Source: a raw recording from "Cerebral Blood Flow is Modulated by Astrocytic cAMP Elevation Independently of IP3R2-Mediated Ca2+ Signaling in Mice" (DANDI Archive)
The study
The authors ask whether a rise in cAMP in astrocytes, the cells that wrap brain vessels, changes vessel diameter, and whether calcium release through IP3R2 is needed. In test mice, cortical astrocytes carry bPAC, a bacterial enzyme that makes cAMP under blue light.

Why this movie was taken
It is one of many recordings, from the control group compared with bPAC mice; it was not chosen for what it shows and may be uneventful. Awake male C57BL/6j mouse, 11 weeks, somatosensory cortex from above, one-photon macroscope. Left: fluorescence of Pink Flamindo in astrocytes (brighter when cAMP rises); vessels are dark, single cells are not resolved. Right: smoothed brightness change from the first 18 s, black -12% to white +12%, mid-grey none. Clip 0 to 119.2 s, 150 frames about 0.8 s apart, each averaging 4 raw frames; an excerpt of a longer recording. Blue light 18.9 to 19.9 s; the even flash then is light leaking into the camera. Blood volume, movement and bleaching also change brightness; motion and bleaching are uncorrected. Scale not recorded; view may be rotated or mirrored.

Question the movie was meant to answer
In a control mouse, does the astrocyte cAMP signal or the appearance of the vessels change around a 1 s blue-light pulse, and if so when and where?

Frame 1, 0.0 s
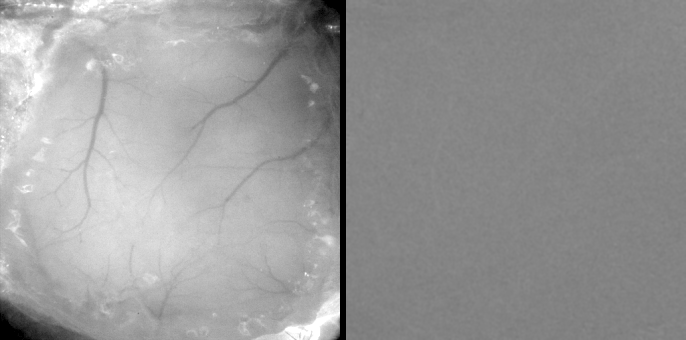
Astrocytes of the somatosensory cortex are at rest here, with about 19 s to go before the blue pulse. Their endfeet wrap the vessels that enter the cortex, and their cAMP is set by adenylyl cyclases, which noradrenaline and other transmitters drive through receptors, and by the phosphodiesterases that break it down. Pink Flamindo reports this cAMP as a sum over many unresolved cells, so the diffuse glow across the window is the pooled astrocyte signal; its unevenness probably reflects expression and illumination as much as cAMP.

Several pial vessel trees cross the cortex as dark, tapering branches, because blood carries no sensor and haemoglobin absorbs light. Their calibre depends on mural-cell tone, but shape alone does not securely separate arteries from veins here. Dilation would broaden a dark trunk, and more blood in the tissue could dim the sensor with no fall in cAMP.

In bPAC mice, blue light would make cAMP inside astrocytes. This control should lack that light-driven source, so it tests what light, arousal and spontaneous blood flow do on their own. The change map is nearly uniform mid-grey, with no vessel pattern or local hotspot, so cAMP signal and blood volume both sit close to their baseline average.

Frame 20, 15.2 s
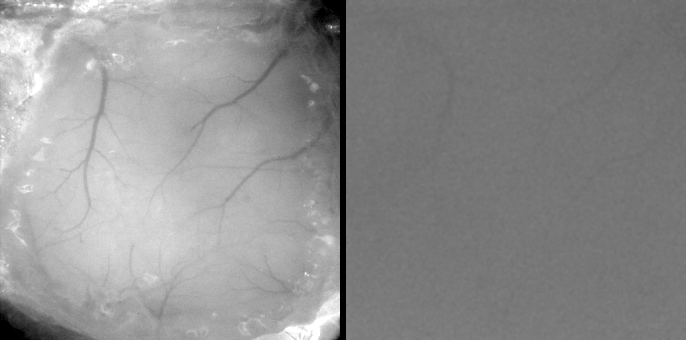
The pial vessels are fluctuating on their own before any blue light, so this control cortex is not perfectly steady at rest. From about 0.8 to 4.8 s the main trunks stand out lighter than the tissue, and their dark contrast is roughly 5–13% weaker than the level they settle at. The left trunk is also 3–5% narrower then, too little to see directly. By 6.4 s the right trunks have recovered and the left one is briefly darker than its settled level; it is 2–4% wider near 10–11 s, and by 15.2 s all three are steady and faintly darker than the baseline average. Its mural cells have therefore probably gone from slight constriction to slight relaxation, through slow vasomotion or a change in arousal, while the right trunks lost and regained absorbing blood with little change in calibre. Brain displacement is negligible here.

The astrocyte signal sinks by about 2% over most of the window, but by almost 4% toward the upper right. A fall in cAMP is possible, but bleaching and rising tissue blood volume are likelier. Any response to the pulse must exceed these spontaneous changes.

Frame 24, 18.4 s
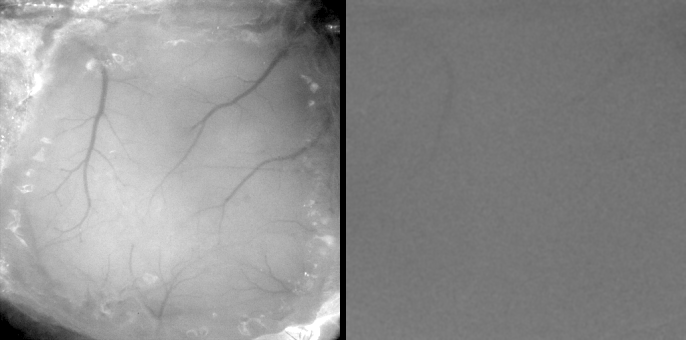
The cortex stays quiet up to the edge of the blue pulse, with no new change in the astrocyte signal or the vessels. Pink Flamindo fluorescence holds slightly below its baseline average across the window, with no local rise, so nothing suggests that astrocytes are making extra cAMP just before the light. The earlier downward drift adds little over these 3 s.

The main pial trunks remain faintly darker than baseline, so they probably still hold slightly more absorbing blood than early in the clip. Which trunk shows this most clearly varies from frame to frame, at about the size of the noise, so I would not read it as one vessel dilating while another constricts; slight brain movement could do the same. The raw view shows no change in calibre. This is the state against which the pulse should be judged: vessels perhaps slightly full, astrocyte signal flat.

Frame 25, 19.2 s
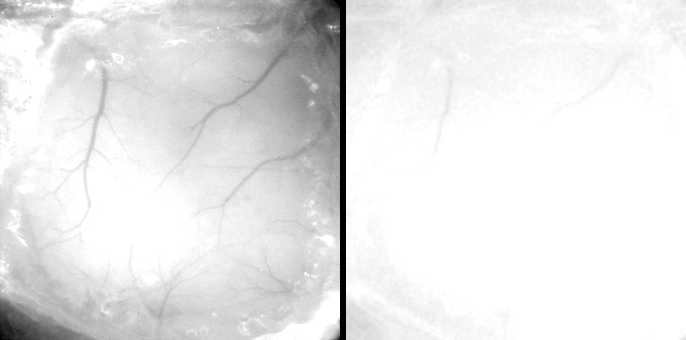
The cortex is now under the blue pulse, and its astrocytes cannot be read during it. The window brightens beyond the +12% limit within one frame, because blue light is reaching the camera. A cAMP rise this abrupt and widespread is implausible: adenylyl cyclases need time to build up cAMP, and this control should lack bPAC. The gain is strongest over the middle and lower cortex and weaker toward the upper edge, which probably reflects how the light falls and scatters rather than where astrocytes respond.

The pial trunks keep the same course and apparent calibre in the raw view, so there is no visible dilation or constriction. Two upper trunks brighten less than the tissue beside them, probably because haemoglobin absorbs strongly in the blue, so less stray light returns from blood; this is not evidence of filling. Any real response has to be judged once the light is off.

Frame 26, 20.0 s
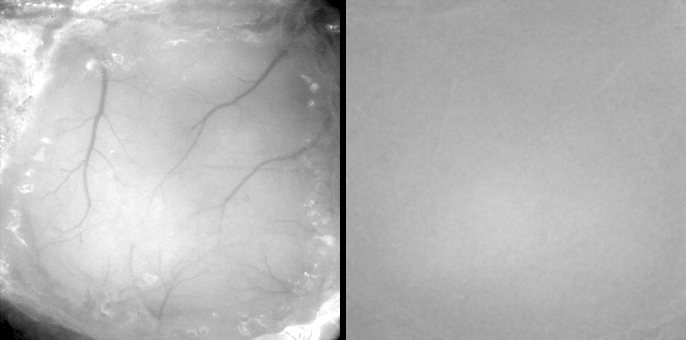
The cortex is just leaving the blue pulse, and it shows no astrocyte response that I can separate from the light. Most of the extra brightness disappears within one frame, as stray light would when the lamp goes off; astrocytes would need phosphodiesterases to clear cAMP, which should take longer. The window still sits a few percent above baseline, highest over the lower-middle cortex. Because this repeats the flash's own pattern, it is probably leftover blue light averaged into the frame, though a small cAMP rise or a brief light effect on Pink Flamindo itself cannot be excluded. Stray light should be gone in the next frame, whereas cAMP should persist or build.

The pial trunks keep their calibre and branching, so mural cells have not visibly relaxed or contracted. Two upper trunks look faintly lighter than the nearby tissue, too weakly to claim constriction; slight movement or stray light could explain it.

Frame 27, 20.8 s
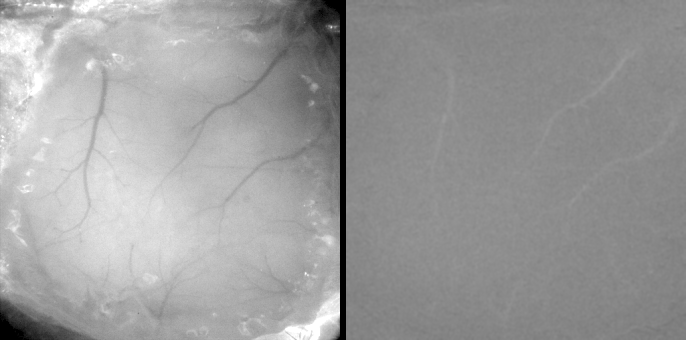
The pial vessels now absorb less light than before the pulse. The dark contrast of the left trunk is about 8% weaker than at 18.4 s and that of the two right trunks about 13–15% weaker, and a short lower trunk lightens too. Leftover light is an unlikely cause, because these vessels brightened less than tissue during the flash. No trunk is more than about 2% narrower, so the change looks more like less absorbing blood in the vessels than like constriction. Similar lightening occurred unprompted near 2.4 s, but a brief movement of the mouse at the flash would fit: in other awake mice the large draining veins lose haemoglobin rapidly when locomotion starts (PMC11931294).

The astrocytes show no local cAMP rise. The flash's uneven glow has vanished within one frame, confirming it as stray light. What remains is an even signal about 1% above baseline, or about 2% above the level just before the pulse. This could be a small cAMP rise, less tissue blood or a brief effect of blue light on the sensor itself: Pink Flamindo is built on mApple (PMC5544736), and other mApple-based sensors stay brighter for hundreds of milliseconds after blue light (PMC11095934).

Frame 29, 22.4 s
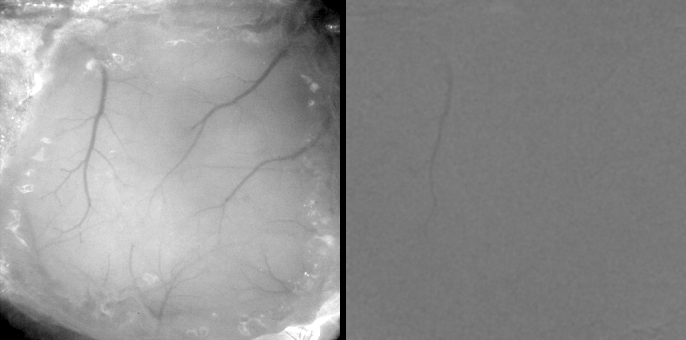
The pial vessels recover from their brief lightening within 1.6 s, and the left trunk overshoots. At 21.6 s the left trunk is back to its pre-pulse contrast while both right trunks are still about 8% short; by 22.4 s the right trunks have also recovered and the left one is about 7% darker than before the pulse, down to its lower reach. Blood has probably refilled all three, with the left refilling faster. The left trunk is not wider, and if anything is about 3% narrower, so relaxing mural cells do not explain its darkening; the same trunk also overshot at 6.4 s with no prompt. The dark line has no light partner alongside and the brain has hardly shifted, which argues against sideways movement.

The astrocyte signal falls evenly, from about 1.3% above baseline to 0.6% below, which is its level before the pulse. The small excess at 20.8 s did not build or persist as a cAMP rise should; returning tissue blood or a fading effect of light on the sensor fits better. Arousal by the flash could have moved the vessels without bPAC, but spontaneous fluctuation remains possible.

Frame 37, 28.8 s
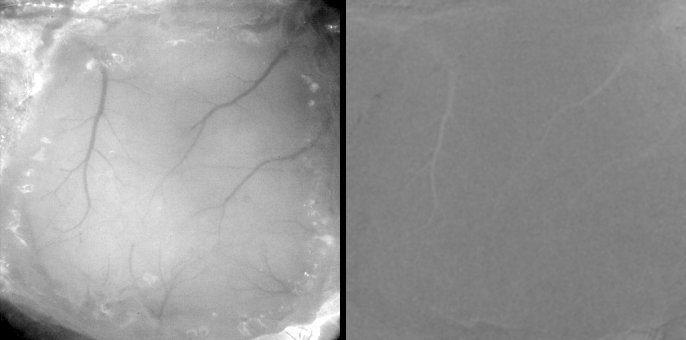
The pial vessels lose absorbing blood again, after the left trunk's overshoot has ended. That trunk's dark line weakens by 23.2 s and is gone by 24.0 s, and all three trunks then sit only 1–5% below their pre-pulse contrast until 28.0 s. By 28.8 s they lighten together, each losing about 10% of its contrast; the lower right trunk looks fainter mainly because it is a fainter vessel. The left and upper right trunks are about 2% narrower at most, so any constriction is slight, and a fall in the blood they contain is the safer reading. Lightening also appears along the window's margins, as it might if the mouse moved or pressure inside the skull changed.

The astrocyte signal stays about 0.6% below baseline until 27.2 s, then rises by under 1% over most of the window and by nearly 2% toward the upper right. Because it rises as the vessels lighten, less tissue blood is a likely cause. Coming 9 s after the pulse, and resembling the unprompted lightening near 2.4 s, this is probably spontaneous or tied to arousal rather than a direct effect of light.

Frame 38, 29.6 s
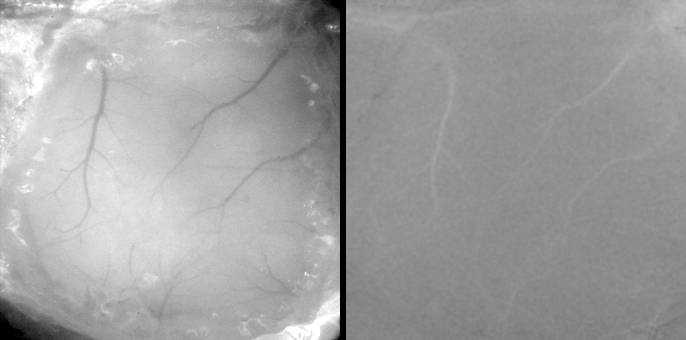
The pial vessels keep emptying, and the change deepens in all three trees at once. The trunks have now lost about 11–16% of their pre-pulse contrast, and the short lower trunk and side branches join in. Such a coordinated change across separate trees suggests a shared drive, such as arousal or a brief movement of the mouse; in other awake mice large draining veins lose haemoglobin quickly at the start of locomotion (PMC11931294). The left trunk is only about 3% narrower and the right ones show no clear narrowing, so the mural cells cannot account for most of the change. No dark line flanks the trunks, which argues against sideways movement, and a focus shift large enough to cost this much contrast would have widened them by more than 10%.

The Pink Flamindo signal rises by another 1.5–2% within one frame across most of the window, most toward the upper corners and without a discrete hotspot. Less tissue blood would unmask fluorescence in this way. A noradrenaline-driven cAMP rise is less likely this fast, because in other mice brief startle gave no detectable astrocyte cAMP change (PMC6981284).

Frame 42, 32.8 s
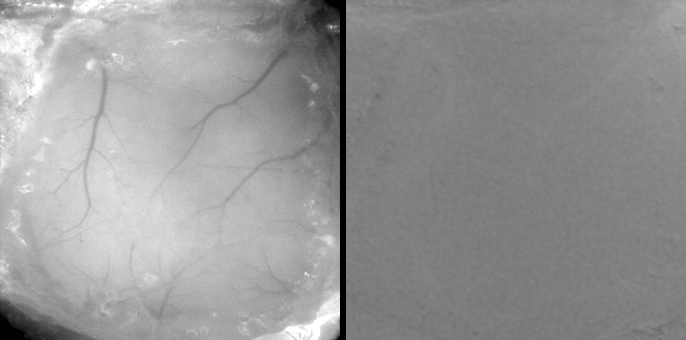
The left pial trunk constricts slightly as the vessels regain part of their blood. Its dark contrast returns almost completely by 31.2 s, yet the trunk is then about 6% narrower than before the pulse, and it stays 4–5% narrower through 32.8 s. The right trunks keep their width within about 2%. The narrowing is too small to see directly and is far from what blur would do, because blur widens a vessel; it probably reflects mural cells tightening around this trunk, as an artery might. All three trunks regain contrast at 31.2 s and then fall back a little, remaining about 4–8% short at 32.8 s, so refilling is incomplete. Displacement is negligible within this interval.

The Pink Flamindo signal falls over most of the window from about 1.7% above baseline to near zero, mostly by 31.2 s, but stays more than 1% up toward the upper right. Phosphodiesterases would probably need longer to clear a real cAMP rise over so much cortex, so changing blood volume fits better. The control astrocytes still show no sustained response to the pulse.

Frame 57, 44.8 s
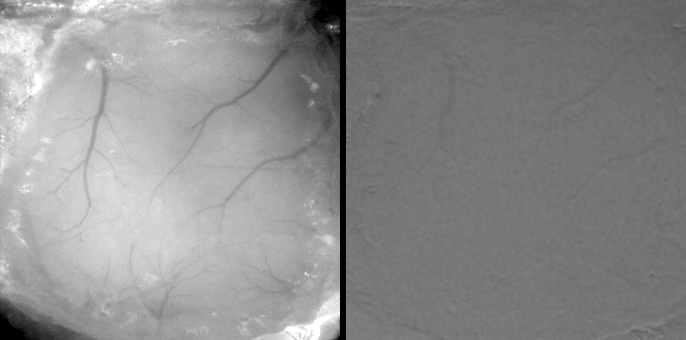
The left pial trunk relaxes back to its resting calibre, and all the vessels regain their blood. The trunk is still about 4% narrower than before the pulse at 35.2 s, but is within 1% of its resting width by 40 s and matches it at 44.8 s, so its mural cells have probably relaxed over roughly 5 s after a constriction of similar length. Trunk contrast recovers unevenly, weakening slightly near 39 s, and by 44.8 s lies within about 2% of the pre-pulse level in all three trees. Slow vasomotion or a settling of arousal could do this. The brain has by now drifted slightly and steadily along the left trunk, which gives some lines a pale edge without explaining the calibre change.

The Pink Flamindo signal sinks with small rebounds near 35 and 40 s, from near baseline to about 0.9% below it, and to 1.7% below toward the upper right corner. Bleaching plus more tissue blood explains this as well as falling cAMP would. About 25 s after the light, these control astrocytes still show no delayed or local cAMP rise.

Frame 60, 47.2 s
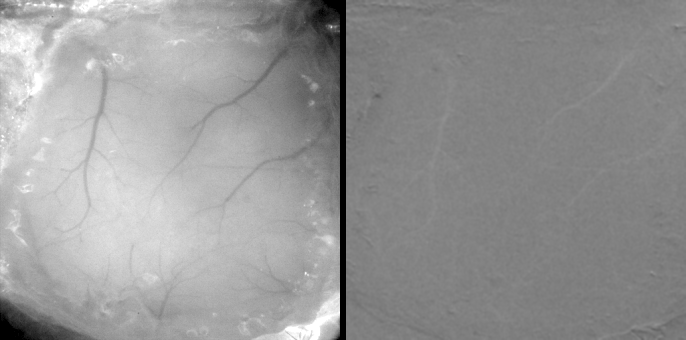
The pial vessels empty again, about 27 s after the light went off and with nothing in the protocol to prompt it. All three trunks, near their pre-pulse contrast at 44.8 s, weaken slightly by 46.4 s and have lost about 8–9% by 47.2 s. They change together, so a shared drive such as arousal or a brief movement of the mouse is likely. The left trunk keeps its width within 1% and the right ones within about 2%, so there is no evidence yet that mural cells are contracting; a fall in the blood the vessels contain is the better reading. The brain hardly moves from frame to frame, so displacement explains the pale and dark edges but not the lightening.

The Pink Flamindo signal rises by a little over 1% across most of the window and by about 2% toward the upper right, to just above baseline, mostly in the last frame. This repeats the pattern at 28–30 s, so less absorbing blood is a likelier cause than astrocyte cAMP. The recurrence strengthens the view that the earlier episode was spontaneous rather than a delayed light response.

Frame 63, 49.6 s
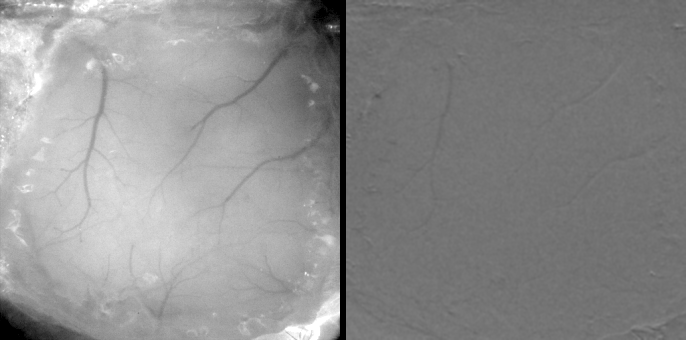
The pial vessels refill within about 2 s, and all three trees take part. The left trunk goes from about 8% below its pre-pulse contrast to 5% above it by 48.8 s and stays there at 49.6 s, down to its lower branches; the two right trunks recover from about 9% below to within 1–2% of that level. The left tree again overshoots, as at 22.4 s. It is not wider but about 3% narrower, so the darkening cannot be put down to relaxing mural cells; blood returning to vessels that had lost it fits better. The paired edges on the right trunks come from the slow displacement built up so far, and the brain does not step in this interval.

The Pink Flamindo signal holds at 48.0 s, then falls evenly to about 1% below baseline as the vessels darken. More tissue blood explains this better than phosphodiesterases clearing cAMP this fast. The left tree's overshoot at 22.4 s, just after the pulse, recurs here unprompted, which suggests a habit of this tree rather than a light response.

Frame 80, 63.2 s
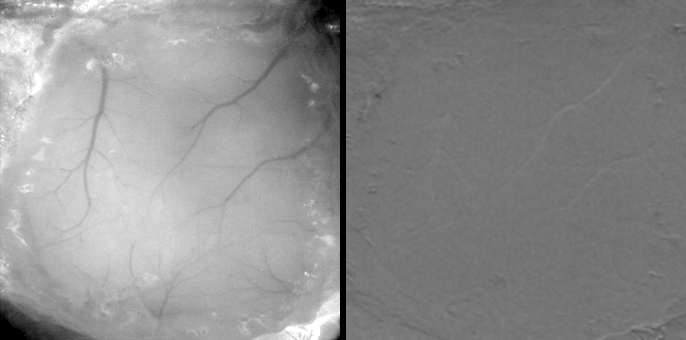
The pial vessels leave the filled state, stay nearly steady for some 10 s, and then empty briefly together. The left trunk's overshoot ends by 51.2 s, and all three trunks then wander between about their pre-pulse contrast and 6% below it. At 62.4–63.2 s they lighten together, the two right trunks to about 8% below and the left to 4–5% below. The left and upper right trunks are within about 2% of their pre-pulse width at the end, so a fall in the blood they contain is likelier than constriction. Slow displacement continues and draws paired edges on side branches, but it does not step when the trunks lighten.

The Pink Flamindo signal drifts down to about 1.8% below baseline by 61.6 s, then recovers evenly by almost 1% as the vessels lighten. The tissue thus brightens when the vessels empty, as at 28–30 and 47.2 s, but on a lower base that bleaching has probably set. More than 40 s after the light, no local cAMP rise is visible in these astrocytes.

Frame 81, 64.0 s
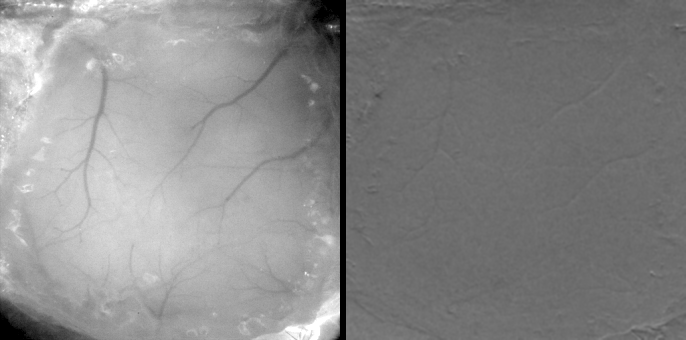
The pial vessels regain blood in all three trees within one frame, so the emptying at 63.2 s was brief. The left trunk goes from about 4% below its pre-pulse contrast to 2% above it, and the two right trunks recover from about 8% below to 3% below. The brain hardly moves between these frames, so this change is real absorption rather than displacement; the paired edges on the upper right trunk and the pale opposite branch reflect the slow drift accumulated earlier. The left and upper right trunks are not wider, and are about 2–3% narrower than before the pulse, so the refilling gives no sign of relaxing mural cells.

The Pink Flamindo signal falls evenly by about 0.7%, to 1.7% below baseline. The dimming again accompanies darkening vessels, as at 22.4 and 49.6 s, which fits more blood in the tissue. An even fall this fast is unlikely to be phosphodiesterases clearing cAMP, and no astrocyte region stands out.

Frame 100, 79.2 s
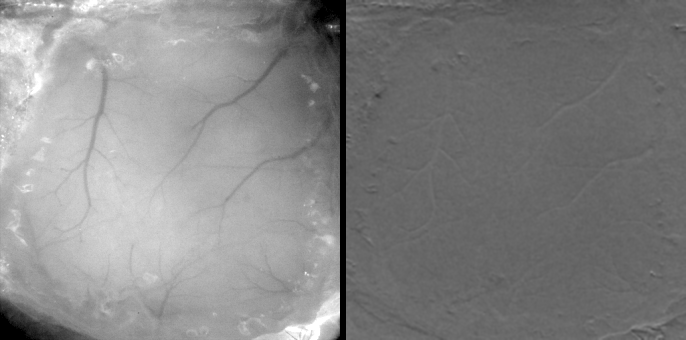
The pial vessels drift slowly into a state of absorbing slightly less light, unlike the earlier emptyings that lasted a few seconds. All three trunks return to about 3–6% below their pre-pulse contrast by 65.6 s and reach 5–7% below by 79.2 s, with little to separate the trees. The left trunk's width is within 1% of its pre-pulse value and the upper right one's within about 1–2%, so higher mural-cell tone is not supported; the vessels may simply hold a little less absorbing blood. The brain keeps drifting slowly along the left trunk, which sharpens the edges of side branches and exaggerates their lightening.

The Pink Flamindo signal meanwhile sinks evenly to about 2.2% below baseline instead of rising, so less blood cannot explain both slow changes. Bleaching fits the dimming; slow focus drift is another possibility. A fall in cAMP cannot be excluded, but nearly a minute after the pulse no astrocyte region stands out.

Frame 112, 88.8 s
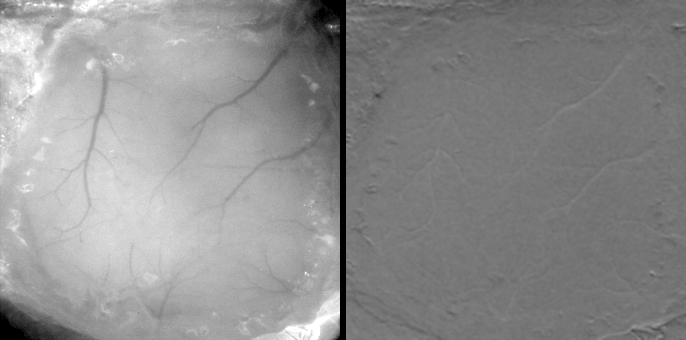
The pial vessels stay lighter than before the pulse, but not steadily: they empty further in two brief episodes. Around 83–84 s all three trunks fall to about 7–11% below their pre-pulse contrast, then the left recovers completely by 84.8 s while the right ones recover only partly. From 86.4 s they empty again, reaching 8–13% below at 88.0 s, and at 88.8 s the left has begun to refill. The left trunk is at most about 3% narrower and the others about 1%, so a sustained rise in mural-cell tone is not supported. Some branches carry a dark edge from the slow displacement, but the brain does not step during these episodes.

The Pink Flamindo signal stays near 2% below baseline, rises by about 0.5% with the first episode, falls back to 2.3% below, and then recovers evenly to about 0.7–1% below by 88.8 s. Bleaching cannot reverse, so part of the dimming must be reversible; because the rises accompany emptying vessels, less tissue blood is the likely cause. A modest cAMP rise is possible, but nothing almost 70 s after the pulse ties it to the light.

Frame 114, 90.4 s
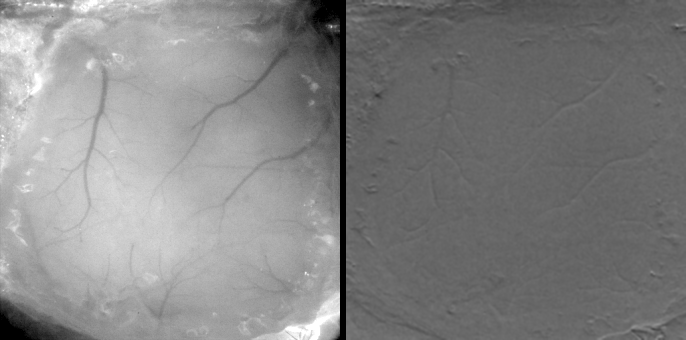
The pial vessels abruptly regain blood in all three trees. By 89.6 s the left trunk has gone from 3% below its pre-pulse contrast to about 5% above it, with its lower branches following, while the upper right and lower right trunks recover from 8–9% below to about that level. The pale lines that remain over the right trunks are mostly edges left by the slow displacement, not a persisting loss of blood. By 90.4 s the left trunk's overshoot is smaller. It is not wider but about 2–3% narrower, so filling without relaxation of its mural cells is the better reading. This tree again overshoots while the others merely recover, as at 22.4 and 49.6 s, which supports a spontaneous habit.

The Pink Flamindo signal falls evenly by about 1.1%, and by another 0.5% in the last frame, to roughly 2.3% below baseline. More tissue blood fits a fall that begins with the refilling; phosphodiesterases clearing cAMP this fast is less likely, and no astrocyte region stands out.

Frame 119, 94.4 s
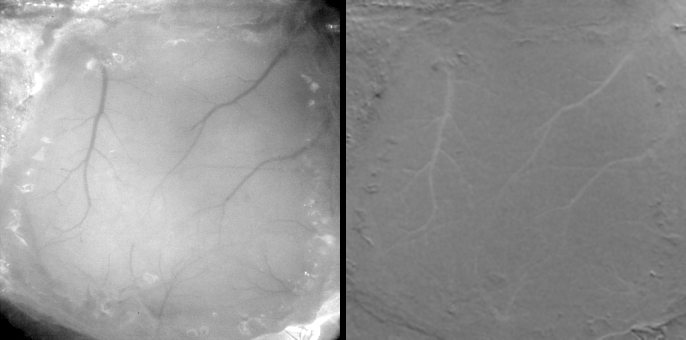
The pial vessels empty together, reaching the strongest lightening of the clip so far. The left trunk's overshoot is gone by 91.2 s, and all three trunks then sit about 5–10% below their pre-pulse contrast until 93.6 s. In the last frame they fall to 13–18% below, slightly more than at 29.6 s, and left side branches and the short lower trunk join in. The left and upper right trunks are about 3–4% narrower, so some constriction has probably begun, though it is too small to explain most of the lost absorption. A shared drive such as arousal or a brief movement of the mouse fits. A focus shift would have widened the trunks, and the displacement does not step here.

The Pink Flamindo signal rises unevenly in time, from about 2.3% to 0.2% below baseline, mostly in the last frame and most toward the upper right corner, where it passes baseline, as at 28.8 s. Less tissue blood probably unmasks fluorescence; noradrenaline-driven astrocyte cAMP is possible but would have to act unusually fast. Almost 75 s after the pulse, this repeat of the earlier episodes again looks spontaneous.

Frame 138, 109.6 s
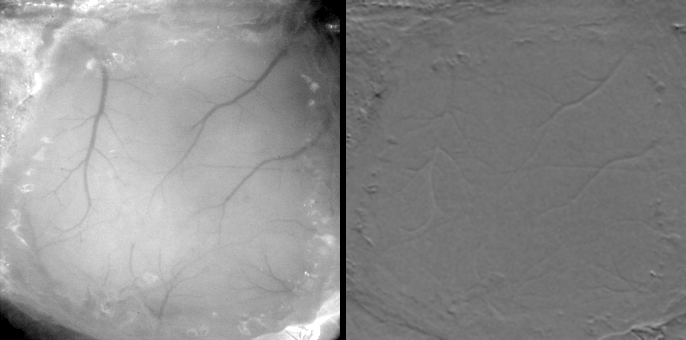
The left pial trunk constricts and relaxes again while all three trees slowly refill. As at 30–35 s, it narrows as the lightening passes its peak, to 5–6% below its pre-pulse width from 96.0 to 100.0 s; it returns to rest by about 106 s and is 1–2% wider at 108–109.6 s. Its mural cells have probably tightened and then relaxed. The upper right trunk changes width by at most about 2–3%. Contrast recovers less smoothly: the left trunk partly refills by 96.8 s while the right ones stay 10–12% below their pre-pulse level, all weaken again at 100.8 s, and by 104.8 s all are within about 2% of it. The brain's slow displacement, with a small extra step at 104.8 s, draws dark and pale edges on the right trunks and a fine vessel between them, but does not hide this recovery.

The Pink Flamindo signal reaches 0.5% above baseline at 95.2 s, dips, peaks near 0.9% above at 99.2 s, stays close to baseline until 104 s, and then falls to about 1.2–1.4% below. Returning tissue blood explains much of this; falling cAMP is possible, but no astrocyte region stands out. Nearly 90 s after the pulse, nothing ties these fluctuations to the light.

